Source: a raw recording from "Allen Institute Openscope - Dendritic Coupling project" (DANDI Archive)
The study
Awake, head-fixed mice, free to run on a wheel, watch Gabor-patch sequences and natural movies that become habitual and are violated in later sessions. Two depths of visual cortex are imaged at once to ask whether coupling between apical dendrites and somata depends on how well input matches predictions.

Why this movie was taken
It is one unselected excerpt of many, from a session with movies in their habitual forward direction; it may be uneventful. Male mouse 656228 (Cux2-CreERT2;Camk2a-tTA;Ai93, 95 days old), primary visual cortex. Layer 2/3 pyramidal neurons express GCaMP6f (grey, brighter when calcium rises with activity). Left: nominal depth 40 µm, aimed at apical dendrites, perhaps with upper somata. Right: 154 µm, aimed at cell bodies. A bright cell can ghost at the same spot in the other panel. Two-photon, 9.5 Hz, 3 raw frames averaged per frame (about 0.3 s), 0 to 50.12 s; motion-corrected and denoised; fixed contrast set separately per panel, gamma 0.7; scale not recorded. Movies: 'flower' 0.7-9.7 s, 'Touch of Evil' 10.7-19.7 s, 'worms' 20.7-29.7 and 30.7-39.7 s, 'flower' 40.7-49.7 s, with 1 s blanks between. Running: 2.5 s means of 0-7 cm/s, except 14 at 37.5-40 s.

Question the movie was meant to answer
Which structures at each depth change brightness, when, and is there any relation to the movies, running or the other plane?

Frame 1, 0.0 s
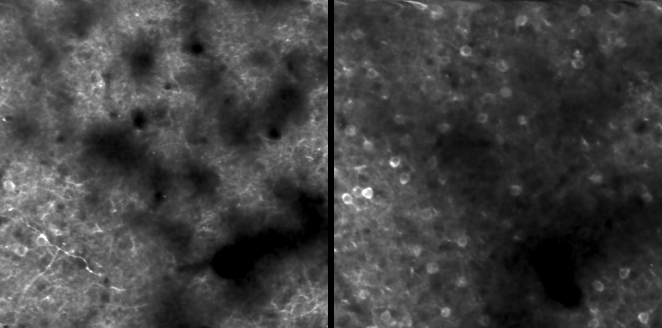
Layer 2/3 pyramidal neurons in primary visual cortex are sitting in the blank just before the 'flower' movie, and the network looks mostly quiet. At 154 µm most cell bodies are dim rings, because GCaMP6f fills the cytoplasm and is largely kept out of the nucleus. A small cluster near one edge is brighter, which could mean recent spiking or simply more indicator; one frame cannot separate these. The close-up cells are faint, with no soma clearly standing out as active.

At 40 µm, the fine mesh is probably mostly apical tuft dendrites of many neurons, with some axons. One beaded, branching process beside a soma-like body stands out, perhaps a well-labelled or active dendrite. The large dark band is probably a surface vessel, whose absorption likely shadows the tissue beneath it at the deeper plane, so dim cells there need not be inactive.

In these neurons, generally, basal dendrites receive much of the feedforward visual drive, while tufts receive feedback and other long-range input. Spikes open calcium channels in the soma and can propagate back into the dendrites; local dendritic events can also raise calcium. The experiment asks whether tuft and soma signals couple differently when familiar input matches or violates prediction; here the movies run in their habitual direction.

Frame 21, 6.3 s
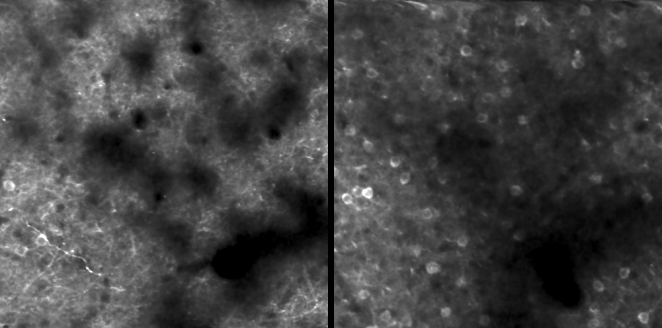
As the 'flower' movie begins, a few layer 2/3 neurons respond strongly while most somata hold their baseline. At 154 µm, one ring brightens modestly at 1.3 to 1.6 s, about 0.6 s into the movie. A second cell, nearly invisible at rest, follows: it peaks at 1.9 s, has lost half its rise by about 3.2 s and is almost gone by 4.1 s. This fits a burst in which calcium entered through voltage-gated channels, then was pumped out and released from GCaMP6f; the gradual fall suggests the burst was not a single instant. A cell at the plane's margin flares at 1.6 s and is over within about 0.6 s. A cell in the bright cluster was raised from 0.6 to 3.2 s with a dip between, so part of its brightness was activity; its neighbour stays bright, perhaps from more indicator or sustained firing. A soma just outside the cluster, bright during the blank, faded by 0.9 s.

At 40 µm, some dendrites brighten at 0.9 to 1.3 s and scattered spots, one group beside the vessel, at 3.2 s, each briefly. The spots could be dendritic segments, spines or boutons. No clear counterpart accompanies the deep flares, but a tuft need not lie directly above its soma. One presentation cannot establish visual tuning.

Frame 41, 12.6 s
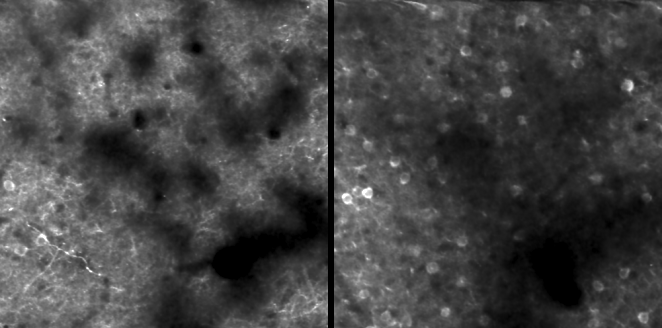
Small groups of layer 2/3 neurons fire in 'flower' and again at the start of 'Touch of Evil', and one tuft branch lights up between the movies. At 154 µm, two somata flare together at 6.6 s, and the cluster soma at 6.9 s, while the neuropil lifts slightly in both planes. Then the two cells that responded early in 'flower' fire again, more strongly in the case of the ring. Both already rise at 10.7 s, as 'Touch of Evil' begins, and peak near 11.3 s. Thin processes beside the slower-fading cell light up too, probably its proximal dendrites, as back-propagating spikes would produce. Two movies with different content have now engaged the same pair, which favours drive by the blank-to-movie transition, though arousal could do the same. The cluster soma also rises briefly at 12.6 s.

At 40 µm, the side branch joining the beaded process brightens sharply along its length at 9.8 to 10.1 s, just after 'flower' ends, and is nearly back by 10.7 s. Other segments around it rise with it while the beaded process stays steady, so this is probably a calcium event spread through one neuron's tuft. No deep soma fires with it.

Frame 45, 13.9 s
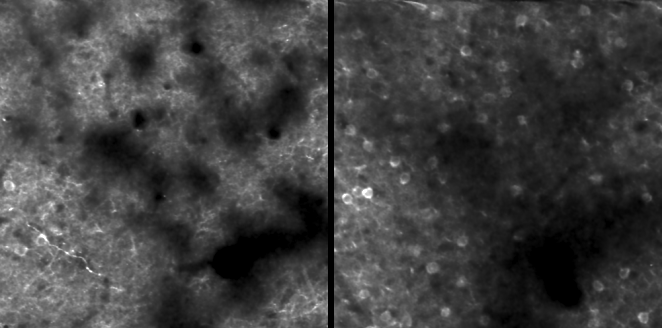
The two layer 2/3 neurons that fired early in 'Touch of Evil' now return almost to baseline, and no other soma visibly takes over, although the movie is still playing. The cell that was already dimmer fades steadily, from a filled disc at 12.6 s to a faint ring by 13.9 s. Its neighbour stays bright through 12.9 s, with a slight rebound, then falls over about a second. GCaMP6f follows a single brief burst down faster than this, so that hold probably means this cell kept spiking, or fired again, before pumps and buffers cleared its calcium. The pair does not stay active while a movie plays, and it also fired early in 'flower'. If the movies drive these cells, the trigger is therefore more likely the change from blank to movie than one particular scene.

One cluster soma stays bright while the other eases. At 40 µm, the tuft mesh holds steady apart from slight weakening of the side branch near the beaded process, so neither somatic decay has an identifiable dendritic counterpart.

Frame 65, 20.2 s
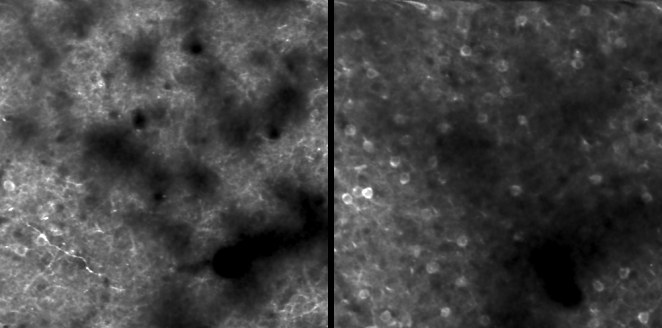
One layer 2/3 neuron fires briefly during 'Touch of Evil', and the rest of the population stays quiet as the movie ends. At 154 µm, a soma on the same side of the plane as the bright cluster is a dim disc at 14.8 s, jumps to its peak at 15.8 s, and has mostly fallen back by 16.4 s. This fast decay fits a short spike burst better than the longer firing inferred for the early responder. The same cell flared 5.9 s into 'flower' and now fires 5.1 s into a different movie. A preference for one scene is therefore not obvious, and spontaneous firing would look the same.

The cluster somata remain bright throughout, which increasingly points to high indicator or resting calcium rather than a response to one scene. In the blank at 20.2 s, no deep soma clearly departs from its baseline. At 40 µm, a short segment not far from the soma-like body brightens from 19.9 s, around movie offset, and is still bright at 20.2 s, but no dendritic counterpart to the 15.8 s flare is identifiable.

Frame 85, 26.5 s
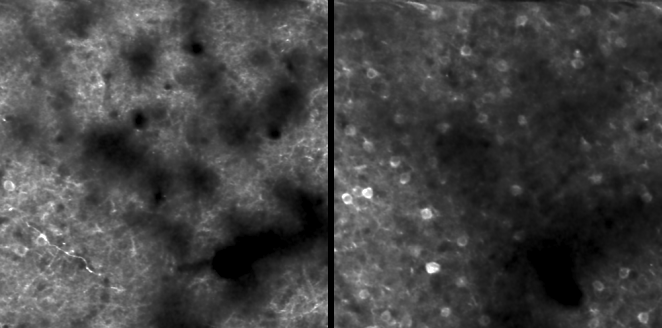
The pair of layer 2/3 neurons that fired early in 'flower' and 'Touch of Evil' fires again as 'worms' starts. At 154 µm, the faint ring already brightens in the 20.5 s frame, which straddles movie onset, and is a filled disc by 20.8 s; its partner rises at 20.8 s with its proximal dendrites. The ring again decays first, nearing baseline by 23.3 s, while its partner rebounds at 23.0 s, as it did about 2 s into 'Touch of Evil'. Three onsets with different content in a row favour drive by the blank-to-movie transition. The ring's rise is so early that anticipation, arousal or temporal blur from denoising must be considered.

Activity then passes to other cells. One cluster soma spikes briefly at 21.8 s, flares with its short processes from 23.0 to 24.0 s and eases by 24.3 s, so it clearly fires on top of its high baseline. Another soma flares at 25.5 s, is still raised at 26.5 s, and is joined by a second nearby that peaks at 26.2 s. These two also fired together 5.9 s into 'flower'.

At 40 µm, a soma near the edge brightens briefly at 20.5 to 20.8 s. The segment bright at 20.2 s fades, with no identifiable match to the deep bursts.

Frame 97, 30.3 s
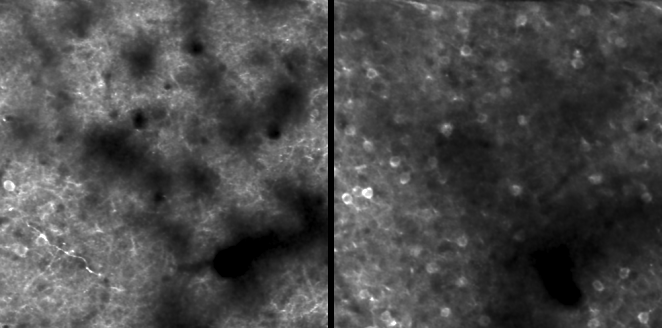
Firing passes briefly among several layer 2/3 neurons late in 'worms', then the plane quietens until the blank. At 154 µm, the two somata bright at 26.5 s fall close to baseline by 27.1 s, a drop that suggests their spiking had stopped and calcium was quickly cleared. By then one cluster soma has changed from a bright ring to a fuller disc. It stays raised at 27.7 s and is a ring again by 28.4 s, so it too fires above its high baseline. A soma farther from the cluster flares around 27.1 s. This staggered firing is consistent with cells preferring different movie content, but could be spontaneous.

About 0.6 s into the blank, at 30.3 s, activity resumes in both planes together. At 154 µm, a lone soma and cells near the plane's margin brighten; at 40 µm, a soma near the edge does too. The mesh and deep neuropil lift by roughly a sixth over the same frame. No such rise followed the previous two offsets, so movie offset alone is a weak explanation. Faster running in the bin starting at 30 s makes arousal or movement more likely.

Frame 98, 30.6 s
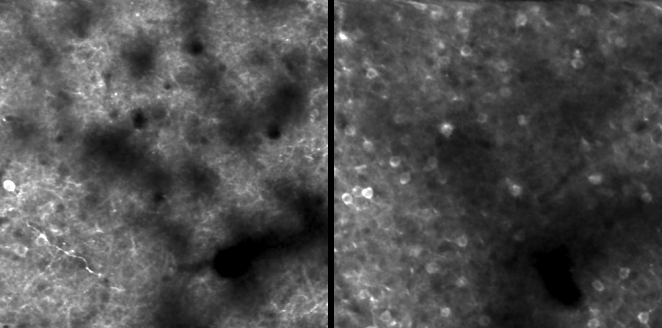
Both planes brighten together late in the blank after 'worms', and several layer 2/3 neurons fire on top of that shared rise. The mesh at 40 µm and the neuropil at 154 µm stand about 20 and 30% above their typical level over the display floor, across the whole field. This fits many dendrites and axons being active at once, as a change in arousal or the start of running could produce; a small movement of the brain could contribute.

At 154 µm, the lone soma brightens further, which fits continued spiking adding calcium faster than pumps remove it. Near the plane's edge, a cell with no clear soma 0.3 s earlier becomes a compact bright body, probably a sudden burst, and a cell near the margin stays raised. The cluster somata change little.

At 40 µm, the edge soma turns from a bright ring into an almost filled disc, so it is probably a superficial layer 2/3 cell body firing strongly rather than a dendritic event. The sudden deep flare has no bright source at the same spot above, arguing against a ghost.

The rises began before the next 'worms' presentation, so its onset cannot have caused them. Running averaged 7 cm/s in this bin, making a shared behavioural state the leading explanation.

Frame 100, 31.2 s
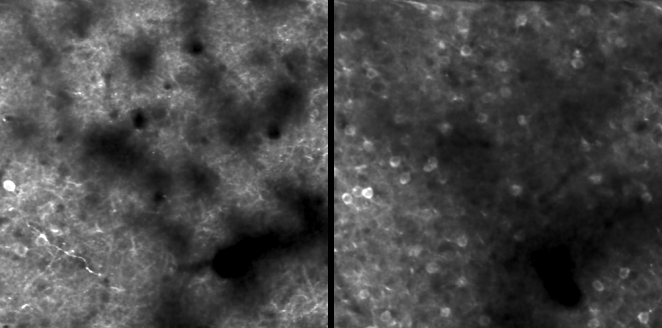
The shared rise in both planes fades and two deep layer 2/3 neurons end their bursts as the second 'worms' begins, while two touching neighbours become modestly active. At 154 µm, the lone soma loses most of its brightness by 30.9 s, so its spiking probably stopped around movie onset. The edge cell holds through 30.9 s, then drops to a small remnant by 31.2 s, a short burst followed by rapid calcium clearance. The neuropil in both planes drops by 31.2 s, about halfway or more back to baseline.

The touching pair brightens at 30.9 s and stays raised at 31.2 s. This could be an onset response or a tail of the preceding shared activity. The two cells that fired at the first three onsets stay at baseline, so the blank-to-movie transition does not drive them reliably; adaptation to the repeat or a different behavioural state could explain the failure.

At 40 µm, the superficial soma stays bright as the deep bursts and the neuropil decay, so its firing is not tightly tied to theirs.

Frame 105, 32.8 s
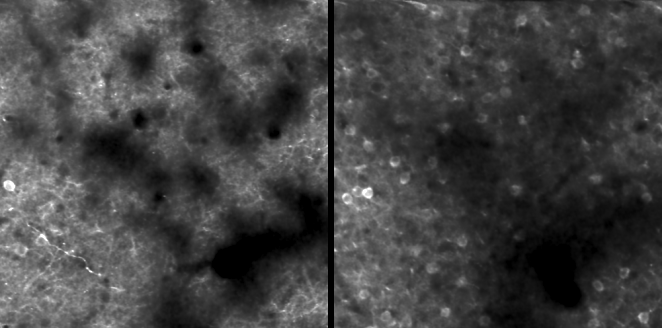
The superficial layer 2/3 soma keeps firing about 2 s into the second 'worms', while the deep population quietens. At 40 µm it remains almost completely filled through 32.2 s, begins to dim at 32.5 s and is a ring again by 32.8 s. A single short burst should have faded sooner, so repeated spiking probably held its calcium high from the blank into the movie before easing. Display saturation may hide smaller steps within that plateau.

At 154 µm, the touching pair fades by 31.8 s, so its response was brief, and no soma flares strongly. The strong early response to the first 'worms' therefore does not recur over a similar period, making a delayed response less likely; adaptation or a change in behavioural state remains possible.

Several short processes in the superficial mesh brighten at different places: two at 31.5 s that fade over the next half second or so, and another that peaks around 32.2 s and has mostly faded by 32.8 s. Their separate time courses suggest events in different dendrites or axons, not one spreading signal. None has an identifiable deep partner, and neither does the superficial soma's decline.

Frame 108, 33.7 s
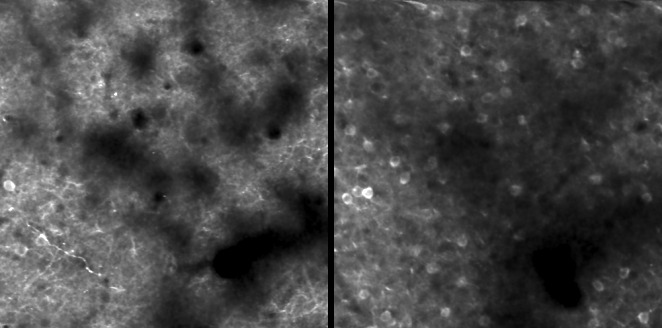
The deep layer 2/3 population stays quiet 2 to 3 s into the second 'worms', with no soma at 154 µm clearly starting or ending a burst. The close-up cells keep their dim rings and the cluster somata hold their high baseline. At the matching point of the first 'worms' (23.3 s), one cluster soma flared with its processes. That flare does not recur, so the same scene content did not reliably drive it; adaptation, a state change or chance firing are all possible.

At 40 µm, the superficial soma dims a little further as a ring, which fits calcium clearance after its long firing ended, with no sign of a new burst. A pair of tiny spots in the mesh far from it looks brighter at 33.4 and 33.7 s, as it also did during the shared rise at 30.6 s; they may be spines or boutons with local calcium entry. At 33.7 s the neuropil of both planes lifts slightly together, a much weaker version of that shared rise, and no soma fires clearly with it.

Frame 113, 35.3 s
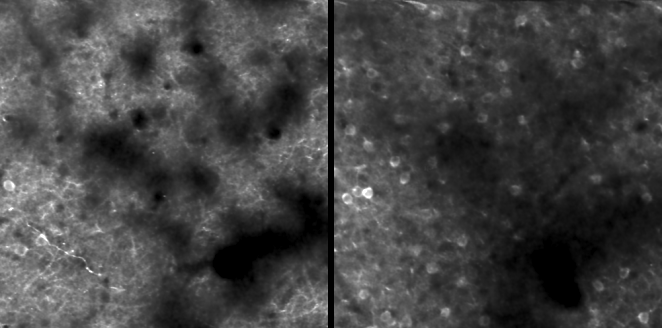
The layer 2/3 network stays mostly quiet as the second 'worms' reaches its midpoint. At 154 µm the scattered rings hold baseline and the cluster somata keep their high brightness, again fitting strong indicator expression or high resting calcium. One small body near the plane's edge is the exception: it brightens modestly at 34.4 to 34.7 s and is almost back by 35.3 s, probably a weak, brief burst.

At 40 µm, the superficial soma fades only slightly further and remains a bright-rimmed ring at 35.3 s. Most of its fall came by about 33.1 s, so this slow tail outlasts what GCaMP6f usually shows after a brief burst. Calcium is probably returning slowly to rest after prolonged firing, perhaps with a few residual spikes; it now sits close to its level before the burst.

The tiny paired spots noted at 33.7 s weaken over the interval, consistent with a brief local calcium event in spines or boutons. The beaded process and surrounding tuft mesh settle near baseline, so most of the brightness there probably reflects indicator content rather than ongoing activity.

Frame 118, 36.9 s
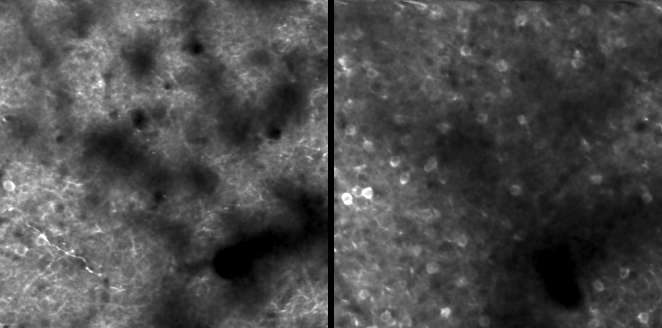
Several deep layer 2/3 neurons become active about 6 s into the second 'worms' as the neuropil of both planes brightens, ending the quiet stretch. At 154 µm, one cluster soma stays a bright ring through 36.6 s and is a nearly filled disc by 36.9 s, so it probably fires a sudden burst above its high baseline. By 36.9 s a body near the plane's edge and cells near its margin also brighten, and the neuropil stands about a fifth above its usual level.

The same cluster soma filled in at almost the same point of the first 'worms' (27.1 s), which would suit scene content. It also fired about 6.2 s into 'flower' (6.9 s), when both planes brightened slightly, so the coincidence does not single out a 'worms' scene. Shared arousal is a strong alternative: the rise spans the field, and faster running appears in the bin starting at 37.5 s.

At 40 µm, the superficial soma is still a ring but slightly brighter, and the tuft mesh rises by about 15% with the deep plane. This resembles the shared rise at 30.6 s more than a response of one dendrite.

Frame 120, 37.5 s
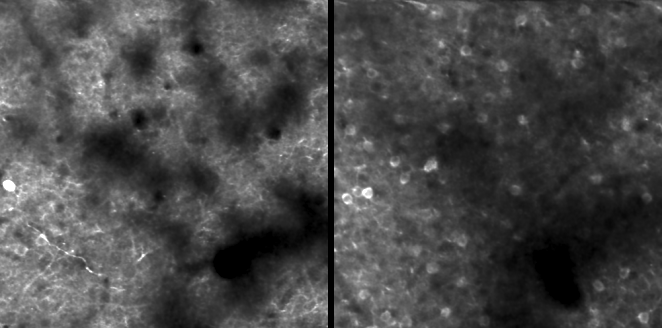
A shared rise peaks in both planes at 37.2 s and begins to ease by 37.5 s, and individual layer 2/3 neurons fire around it. The mesh and the deep neuropil reach about 20 and 25% above their usual level across the field, so many processes are probably active together, though slight brain movement could contribute. At 154 µm, the touching pair that was modestly active at 30.9 s flares strongly at 37.2 s, then eases, fitting a short burst. The cluster soma that filled in at 36.9 s is a ring again by 37.5 s, and the patch near the edge fades, so those bursts were brief too. A soma on the opposite side of the plane brightens at 37.5 s.

At 40 µm, the superficial soma jumps at 37.2 s and is a saturated disc at 37.5 s, so it fires strongly again. It rises as the nearby-positioned cluster soma falls, which argues against a ghost. A short branched process also lights up at 37.5 s, probably a dendritic segment, but its parent soma is unknown.

The superficial soma and the touching pair were active around both large shared rises, which suggests they follow behavioural state. The rise began while mean speed was still 3 cm/s, so it may precede the faster running; the 2.5 s bins cannot time that exactly.

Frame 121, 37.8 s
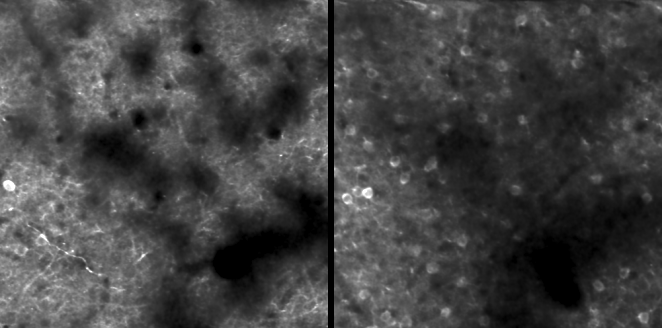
The bursts under way at 37.5 s wind down as the shared rise in both planes ends. The mesh and the deep neuropil are back at their usual level by 37.8 s, and no new cell clearly takes over. At 40 µm, the superficial layer 2/3 soma is still very bright, but its dimmer centre is starting to show again within 0.3 s of the saturated peak. Its spiking has probably slowed or stopped, letting pumps begin clearing calcium. Its earlier firing held a plateau for more than a second, so this looks like a shorter burst, although saturation could hide the true peak.

The short branched process in the tuft mesh stays bright or begins to dim, and a thin process near the plane's edge dims, consistent with brief dendritic or axonal calcium events. At 154 µm, the touching pair goes from partly filled bodies to dim rings, completing a rapid decay, while the cluster somata hold their high baseline.

These near-simultaneous declines do not establish coupling between one cell's soma and its dendrites, because the whole field falls with them. The faster-running bin has begun as the population signal drops, so running pace itself does not hold it up; a transition in arousal or movement fits better.

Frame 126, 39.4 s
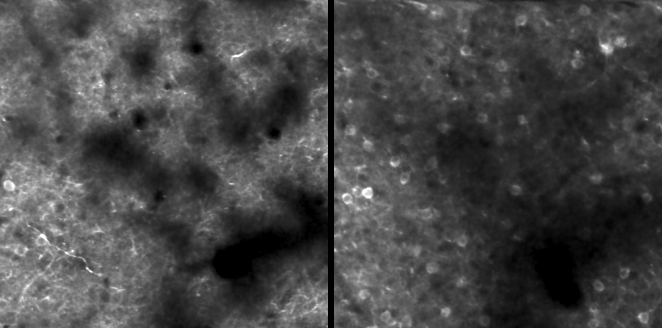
After about a second of quiet, one deep layer 2/3 neuron begins a strong burst late in the second 'worms'. At 154 µm its soma is barely visible through 38.8 s, rises at 39.1 s and is much brighter at 39.4 s. A thin process leading from it also lights up, probably a dendrite carrying back-propagating spikes, and an adjacent soma brightens more modestly.

At 40 µm, a short process rises over the same two frames, offset from the deep cell's position by about a tenth of the field. This is the best candidate yet for a tuft counterpart: the offset and different shape argue against a ghost. In two other recordings of this field in the same mouse, the process again brightens with a cell at this deep position, which makes the match probable although no connecting trunk is visible. Two other short segments flash at 39.1 s and fade at once, without that pairing. The superficial soma meanwhile decays to a ring by 38.5 s and the short branched process fades, both fitting calcium clearance.

No similar flare came about 8.4 s into the first 'worms', so reliable scene drive seems unlikely. Faster running in this bin could contribute, though few cells respond.

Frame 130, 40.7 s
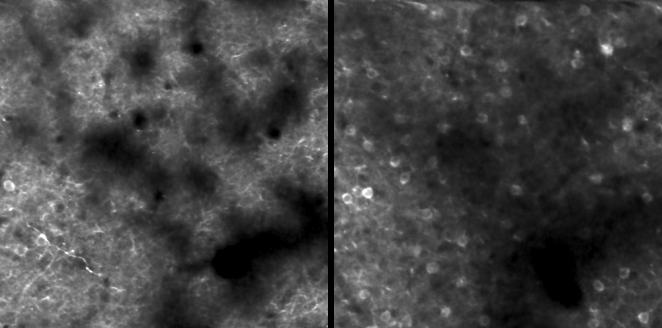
The deep layer 2/3 neuron that began firing late in the second 'worms' carries its burst into the blank. At 154 µm its soma is brightest around 39.7 to 40.0 s and only partly dimmed by 40.7 s, so spiking probably outlasted the movie briefly. Its thin processes show best at 39.7 s and fade over the next 0.6 s, ahead of the soma, as expected where a high surface-to-volume ratio speeds calcium clearance. The adjacent soma also falls early.

At 40 µm, the short process stays bright through 40.0 s, weakens at 40.3 s and is faint by 40.7 s. Its rise with the deep soma and earlier fall, like that cell's processes, support the tuft match. Other segments, beside the soma-like body and among those that lit with the side branch at 9.8 s, brighten at 40.0 to 40.3 s and fade by 40.7 s; the side branch itself rises only slightly.

Another deep soma brightens abruptly at 40.3 s, about 0.6 s into the blank, and eases by 40.7 s. It is the cell that rose at 37.5 s during the movie, and not the lone soma of 30.3 s. An offset response is therefore poorly supported.

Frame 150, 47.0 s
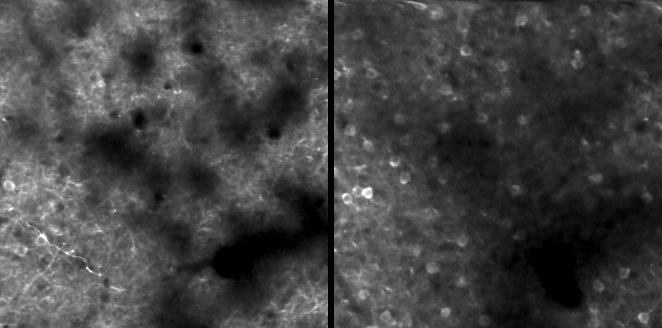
Single layer 2/3 neurons fire in turn during the second 'flower' while most of the population stays near baseline. At 154 µm, the two somata carrying bursts out of the blank keep fading, so movie onset did not sustain their firing. One of the two early responders, the ring, brightens modestly at 41.9 s, 1.2 s into the movie, as it did early in the first 'flower'; its partner stays silent. Another ring fills at 41.9 s, saturates at 42.2 to 42.6 s and is a ring again by 44.1 s, a strong burst. This cell fired 5.9 s into the first 'flower', so the same scene did not trigger it.

A thin process flashes at 44.4 s. A nearly invisible soma rises modestly by 44.8 s, peaks at 45.7 s and is faint by 47.0 s, probably from repeated spiking; it was silent in the first 'flower'. A cell near the plane's edge fires briefly at 46.3 s. These bursts follow the fast-running bin, so they did not require that pace.

At 40 µm, the superficial soma remains a ring, and no dendrite can be matched to these bursts.

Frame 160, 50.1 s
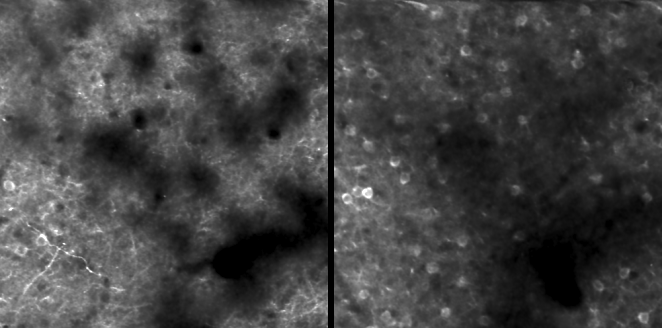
The deep layer 2/3 population is quiet as the second 'flower' ends, while one neuron's branch in the superficial mesh is strongly active. At 40 µm, the side branch joining the beaded process brightens along its length at 48.5 to 48.9 s, eases, peaks again at 49.8 s and is fading by 50.1 s. Segments well away from it brighten in step, while the beaded process and most of the mesh do not. A focus shift would not select those pieces, so this is more likely a calcium event spread through one neuron's tuft, driven by synaptic input or by that cell's own spikes.

The same segments lit at 9.8 to 10.1 s, just after the first 'flower' ended, and most stayed dim at the ends of 'Touch of Evil' and the first 'worms'. That makes this one of the closest repeats in the movie. The second event started more than a second before offset, so offset alone cannot explain it; late 'flower' content, or chance, could.

At 154 µm, no soma flares and a few rings dim slightly, so the tuft has no visible somatic partner; its cell body may lie outside the imaged plane. No deep soma shows an offset response by 50.1 s.

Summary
Layer 2/3 pyramidal neurons fire sparsely. Spikes admit calcium, GCaMP6f brightens, and clearance dims the cell over about a second. At 154 µm, one pair of cells fired near the start of the first three movies (peaks at 1.3-1.9, 11.3 and 20.8-21.4 s), then stayed silent at the second 'worms'; only one of them rose again in the second 'flower' (41.9 s). Another two fired together at 6.6 and 25.5-26.5 s. A bright cluster soma burst repeatedly on a high baseline, and further cells fired singly, including from 39.1 s into the blank and at 42.2, 45.7 and 46.3 s.

Both planes brightened together, across the whole field, at 30.3-30.9 s and 36.9-37.5 s, by 20-30% above the display floor at their peaks. A superficial soma fired from about 30.3 to 32.5 s and again at 37.2-37.8 s, around those rises. Otherwise the 40 µm mesh was fairly steady, apart from brief flashes of short processes and a strong event in one side branch and its neighbours at 9.8-10.1 s and again at 48.5-49.8 s.

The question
Partly. The movie shows which structures change: individual deep somata (26.5 s), one superficial soma (32.8 and 37.8 s), short processes (37.8 s), one tuft (50.1 s) and the neuropil of both planes (30.6 and 36.9 s). For the movies, the early pair suggests a response to movie onset rather than to particular content, but it failed at the repeat of 'worms', and one cell began to brighten so close to onset that anticipation or blur is possible. The cluster soma fired about 6.2-6.4 s into both 'worms' and also into 'flower', so it does not single out a scene. For running, the two shared rises fall in the 7 cm/s bin and just before the 14 cm/s bin. This suits arousal or movement onset, but the 2.5 s bins cannot show order. Between planes, the shared rises are population-wide and do not report coupling within a cell. The process and soma rising together at 39.1-39.4 s are the one probable match. The process brightened with a cell at the same deep position in two other recordings of this field, although in one of them that deep cell also fired with little or no signal in the process.

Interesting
1. The early pair fired at three movie onsets with different content, then failed at the repeat of 'worms'. In another recording of this field at the same age, one of the two cells rose within about 1.5 s of four of five onsets, but also at other times. This could be a transition response that adapts, or behavioural state. Moderate confidence in a link to onset, low in its cause. Test: randomise repeats and blank lengths over many trials, with pupil and running recorded.

2. The side branch and separate segments lit together late in 'flower' or at its end, both times. In the other same-age recording they lit during both 'Touch of Evil' and 'flower' but not in every 'flower', so the timing here may be chance. High confidence that it is a real calcium event rather than focus, moderate that the pieces are one tuft, low that the scene drives it. In layer 5 cells of this area, most tuft events are widespread and shared with the soma (PMC6974354); whether that holds for layer 2/3 is what this project can ask. Test: volumetric imaging to trace the branch to its soma.

3. The superficial soma held a plateau for almost 2 s and then decayed slowly, while most deep bursts were shorter. It was active around both shared rises, so it may follow arousal; superficial cells may fire longer, or this cell may buffer calcium more strongly. High confidence in the long event, low in any depth difference. Test: targeted recording of spikes during imaging, across many cells at both depths, with pupil and running sampled finely.

